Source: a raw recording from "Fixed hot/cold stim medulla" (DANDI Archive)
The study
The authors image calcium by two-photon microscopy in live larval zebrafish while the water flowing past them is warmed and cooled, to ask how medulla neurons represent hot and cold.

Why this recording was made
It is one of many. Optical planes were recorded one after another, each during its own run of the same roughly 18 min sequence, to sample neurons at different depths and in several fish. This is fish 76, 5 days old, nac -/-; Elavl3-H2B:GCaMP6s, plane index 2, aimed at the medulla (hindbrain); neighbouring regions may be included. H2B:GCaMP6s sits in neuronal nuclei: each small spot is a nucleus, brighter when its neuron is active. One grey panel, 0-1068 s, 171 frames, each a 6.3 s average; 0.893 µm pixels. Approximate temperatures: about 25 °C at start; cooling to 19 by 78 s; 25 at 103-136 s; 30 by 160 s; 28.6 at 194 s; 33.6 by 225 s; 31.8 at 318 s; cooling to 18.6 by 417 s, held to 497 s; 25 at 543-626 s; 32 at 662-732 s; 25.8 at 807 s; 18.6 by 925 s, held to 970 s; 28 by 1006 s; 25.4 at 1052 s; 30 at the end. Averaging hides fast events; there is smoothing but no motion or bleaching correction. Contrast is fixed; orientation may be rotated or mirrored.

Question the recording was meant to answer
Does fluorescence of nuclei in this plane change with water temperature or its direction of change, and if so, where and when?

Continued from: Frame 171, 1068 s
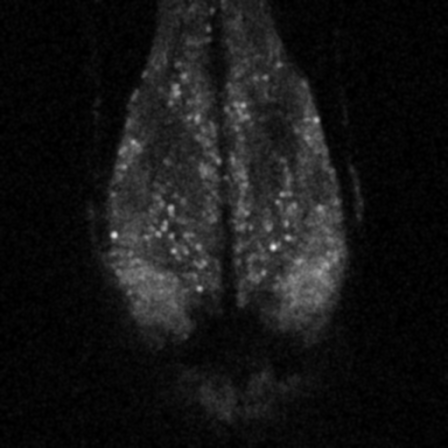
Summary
Neurons across this hindbrain plane form several populations with different temperature-related activity, probably driven through trigeminal and spinal sensory pathways. Mid-lateral groups on both sides raised nuclear GCaMP6s in warm water (about 151-333, 647-760, 1018-1024 and, weakly, 1062-1068 s) and were mostly quiet near 25 °C. They are not purely heat cells: about ten of 26 heat-active nuclei also lit in the first cold (69-82 s), and some again in the later ones. Caudal paramedian neurons, already bright at 0 s, tended to do the opposite: they strengthened in cooling and dimmed in every rewarming, at 94-101, 151, 647 and 986-993 s, and later, by 553-565 s, in the slow one; they recovered partly at steady 25 °C and modestly in sustained heat. Rostral tip cells fired explosively from 327 s as cooling from heat began, activity spread outward from them to about 408 s, then waned and ended by 565 s; in the final cooling they answered late and in fewer cells (924-974 s). Putative granule-cell masses lit up late in all three coolings, then partly faded.

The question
Partly. Fluorescence changes with temperature in distinct, mostly bilateral groups. Mid-lateral neurons follow departure from about 25 °C, most strongly heat (232-302, 666-741 s). Granule-cell masses respond late in cooling (69, 408, 930 s), fitting a cold threshold with partial adaptation. Paramedian neurons are high in cold and low in warmth, with history mixed in. The tip activity at 327-509 s cannot be read as simple coding of falling temperature: it spread in an ordered way, outlasted the cooling and was not repeated when the water next cooled from 32 °C in this plane. Limits are one fish and plane, few repeats, approximate temperatures, saturation, slow nuclear calcium, unmeasured arousal or swimming, and tissue shifts linked to warming (119, 151, 547, 647, 1018 s) that change which cells are in focus. Neighbouring planes of this fish support the tip, paramedian and mid-lateral patterns; regression on tracked nuclei is still needed.

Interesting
1. Tip activity began at two foci and recruited neighbours in order of distance, at very roughly 0.5 µm/s. It may be a local seizure-like or spreading discharge primed by heat: other planes of this fish showed sudden, minutes-long activation of most of the hindbrain, once at this cooling and elsewhere during heat, whereas recordings from two other fish did not. Sure of the ordered spread, unsure of the cause; graded cooling thresholds could mimic it. Test: repeat in more fish with shorter or milder heat, field-potential and heart-rate recording, and volumetric imaging.

2. Some mid-lateral nuclei responded to both heat and cold. They may signal thermal discomfort, or swimming and arousal at either extreme. Moderately sure of the overlap in the first cooling, less in later ones, where it hardly exceeded chance. Test: tail recording, and small steps either side of 25 °C with motion-corrected tracking.

3. Granule-cell-like masses brightened late in each cooling and lost part of this in the cold holds (427-434, 955-980 s). Adapting input about cold, or about attempted swimming, could explain it. Fairly sure of the timing; identity is open, since the plane may lie below the cerebellum. Test: register the plane to a brain atlas, use a granule-cell line, and record fictive swimming with and without paralysis.

